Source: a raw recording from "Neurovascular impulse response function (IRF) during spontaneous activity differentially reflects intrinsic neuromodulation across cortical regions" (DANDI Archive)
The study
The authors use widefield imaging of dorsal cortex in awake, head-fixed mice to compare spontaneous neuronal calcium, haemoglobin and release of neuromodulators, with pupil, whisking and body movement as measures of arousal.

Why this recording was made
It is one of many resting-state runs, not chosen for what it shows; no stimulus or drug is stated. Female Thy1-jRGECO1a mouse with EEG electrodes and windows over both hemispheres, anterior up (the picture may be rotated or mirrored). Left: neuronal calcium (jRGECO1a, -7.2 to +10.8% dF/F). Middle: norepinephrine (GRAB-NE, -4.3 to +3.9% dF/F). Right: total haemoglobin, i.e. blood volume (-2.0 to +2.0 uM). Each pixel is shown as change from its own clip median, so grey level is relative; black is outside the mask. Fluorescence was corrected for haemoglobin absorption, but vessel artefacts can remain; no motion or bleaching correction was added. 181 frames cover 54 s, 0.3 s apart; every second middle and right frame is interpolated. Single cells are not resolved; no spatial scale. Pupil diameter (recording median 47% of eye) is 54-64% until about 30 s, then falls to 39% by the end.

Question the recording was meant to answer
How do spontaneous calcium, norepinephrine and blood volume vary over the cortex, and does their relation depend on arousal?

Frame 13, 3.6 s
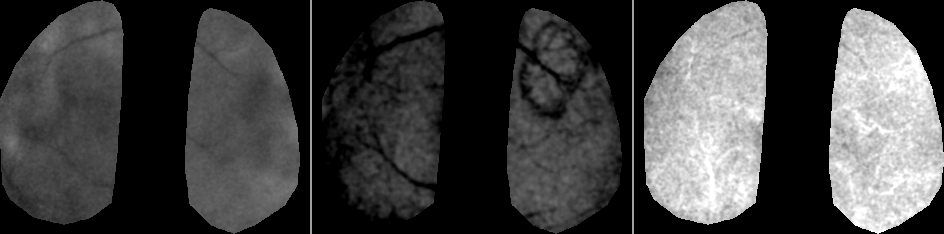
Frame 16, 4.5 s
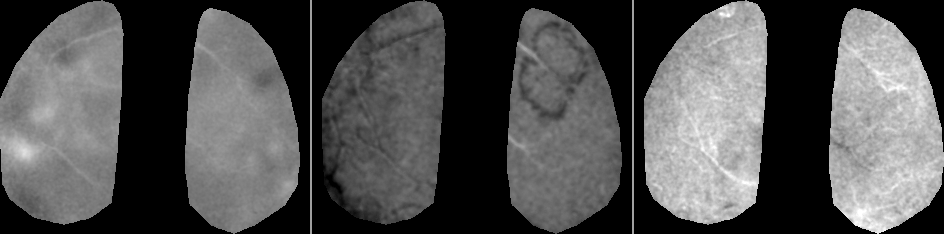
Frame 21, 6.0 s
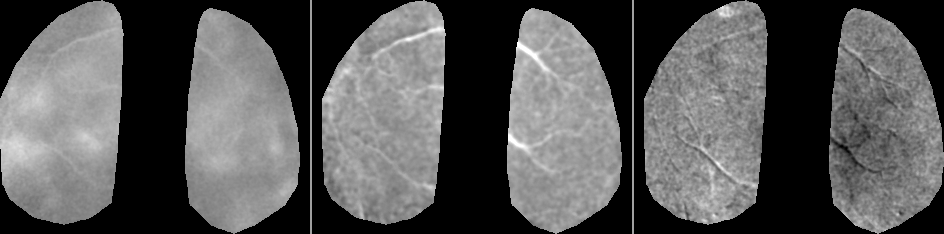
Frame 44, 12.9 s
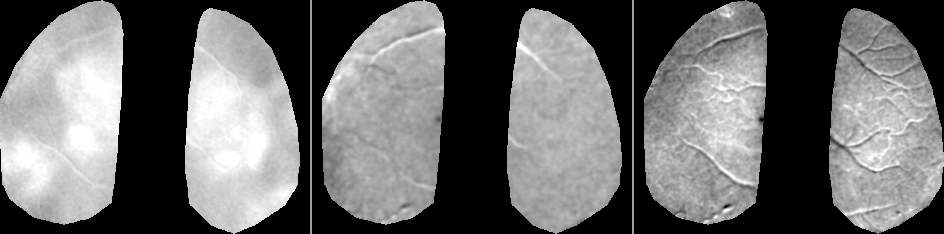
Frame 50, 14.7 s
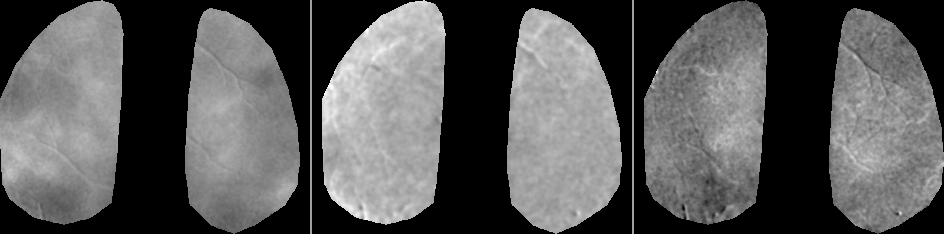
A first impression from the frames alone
Rim and large vessel vary independently in the norepinephrine signal, suggesting two separable sources. Seen: a fixed double loop is dark at 3.6, 21.6, 30.6, 35.4, 40.2, 48.0 and 54.0 s and bright at 18.0 and 50.7-51.0 s, with no matching loop in blood volume. It does not simply follow the vessels. At 4.5 and 36.9 s parts of the loop stay dark while the nearby large vessel is bright. At 18.0 s the loop is bright while the vessel is dark. At 23.1, 27.6 and 41.4 s the vessel is bright with little or no bright loop. Inference: at least two components are mixed, one carried by the loop and tissue, the other by vessels (haemoglobin or movement). If the loop marks tissue with unusual sensor gain, such as an expression or window border, the 18.0 and 51.0 s rises are better candidates for real sensor change than those at 22.8-23.1 or 41.4 s. The loop could instead be an optical border sensitive to focus, so its cause is open.

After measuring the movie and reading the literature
Norepinephrine-image rings track blood volume, probably artefact
A looped outline that flashes in the norepinephrine picture of a mouse brain mirrors moment-to-moment blood volume and recurs, with other shapes, in four of four mice carrying the working sensor, so its flashes are poor evidence of norepinephrine release, although the one control mouse did not settle the cause.

What could not be tested comes first. Raw images are not available, axial movement was not measured, and the single mutant-sensor control did not reproduce the ring. The cause is therefore inferred.

Seen: a double loop over right anterior cortex is present in the norepinephrine channel, about six times stronger than the largest of 230 shifted masks, with little trace in calcium or blood volume. It stays in place. The large vessel has a partly different time course: bright with the loop dark or neutral at 4.8, 22.8 and 41.4 s; near zero with the loop bright at 18.0 and 51.0 s. PCA also separates a vessel pattern. They are not independent: r = 0.42, and the loop is bright at 27.6 s. Several of the reader's times are interpolated frames.

Two components are supported: nearby GRAB and blood volume together explain 94 % of loop contrast. The further step, that 18.0 and 51.0 s are better candidates for sensor change, is not. Loop contrast mirrors blood volume (fast r = -0.88), alike in both halves, and those bright moments are blood-volume dips. The residual lag has blood volume leading, in 8 of 10 half-clips of five GRAB-NE movies, whereas release causing constriction predicts the reverse. The 18.0 s event is one sample long.

Similar lobed rings occur in 4 of 4 GRAB-NE mice (5 of 5 movies). In all five, held-out slope is steeper on rings than in ring-free boxes, but correlation alone is not specific: ring-free boxes reach -0.87. The mutant mouse has an arc of opposite sign that is also present in its blood-volume map, so it is probably over-correction and not the same thing: 0 of 1. This leaves sensor gain, and even true signal, less excluded than the ring's timing alone suggests. Against a fixed expression rim, outlines in this mouse's two clips do not overlap after vessel registration.

Could processing have made it? Subsampling 10 Hz maps to one in six can alias pulse and breathing into fast changes, and median subtraction makes grey relative; neither draws a ring. The authors' correction uses haemoglobin, which has no ring there, so it is unlikely to have added one but may have failed to remove one.

I favour a surface border or incomplete correction (about 60 %), ahead of sensor gain (18 %), surface tissue (15 %) and true norepinephrine (7 %). Also against me: a strong tissue-shared term (partial r 0.92) and a weakly positive slow relation to blood volume (0.28).

The record does not mention rings and the paper was not found. The nearest paper opened documents haemodynamic signals in GFP and GRAB imaging. The useful result is a caution: mask such rings before mapping norepinephrine.

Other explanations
A. Rim of high sensor gain or expression (reader's idea). FOR: loop scales with nearby tissue (gain 1.48, R2 0.95; 1.68 in the other clip); the one mutant lacks the same ring. AGAINST: an independent HbT term (partial r -0.90 given tissue); outline differs between clips of one mouse (Dice 0). Fast vs slow gain is mixed: 1.60 vs 1.28 here, 1.58 vs 1.75 in the other clip. A sister sensor in a matching set-up is given by neonatal sinus AAV, which does not predict local rims; delivery here is unknown. About 18 %.
B. Growing or retracting surface tissue (membrane, microvessels). FOR: lobed edge, changed outline. AGAINST: no ring in HbT; date of the second clip unknown. About 15 %; overlaps with the main explanation.
C. True local NE difference. FOR: sensor-specific so far (mutant 0 of 1). AGAINST: zero-lag or HbT-leading order, one-sample flashes, changing outline. About 7 %.
D. Scaled vessel signal: rejected (r 0.42, 0.007).
E. In-plane movement of a fixed outline: weakened here (template SD 1.22 vs gradient terms 0.66, 0.75), not in the other clip (0.99 vs 1.16, 0.81). The vessel component correlates with vessel embossing in HbT (r 0.55 here), so it is partly movement-like.

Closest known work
Nearest: PMC12119086 (passages opened): GFP-only mice show haemodynamic occlusion signals comparable to GRAB sensors including GRAB-NE, heterogeneous over cortex. Same: sensor-independent green-fluorescence change tied to vessels. Differs: mainly two-photon; no ring in the passages read.
PMC11177117 (passages opened): widefield system with wavelengths matching this record and correction using HbO/HbR and fixed estimated path lengths, in jRGECO1a mice with GRAB-ACh. Same: method. Differs: no ring in passages read.
PMC12752041 (not opened, abstract opening only): macular rings tested as optical interference; retina.
What is left as new: only the description of closed rings, seen in 4 of 4 GRAB-NE mice, with a steeper inverse relation to blood volume; not found in print in ten searches.

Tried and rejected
Withdrawn on rechecking: that the mutant shows the same ring. Its arc (held-out r +0.92, +0.90) has a matching HbT arc (slope 0.22, 0.23 uM/uM; GRAB vs HbT ring contrast r 0.91, 0.94), as over-correction by local HbT would give; GRAB-NE rings have HbT slopes from -0.07 to +0.11. Withdrawn: held-out correlation as proof of a ring; ring-free boxes also correlate (down to -0.87), only slope and shape differ. In ring boxes the opposite sign also holds out (r 0.52 to 0.92), partly tissue enclosed by the rings. First 'inside loop' mask had 3 pixels and was discarded. Loop contrast vs pupil r 0.25 (p 0.21), vs movement 0.21; nearby GRAB vs pupil 0.61. Travelling front: not seen, same place in both halves. Whole-field fast GRAB vs HbT is strongly negative only in this mouse (-0.71, -0.65), -0.37 to -0.02 in the others.

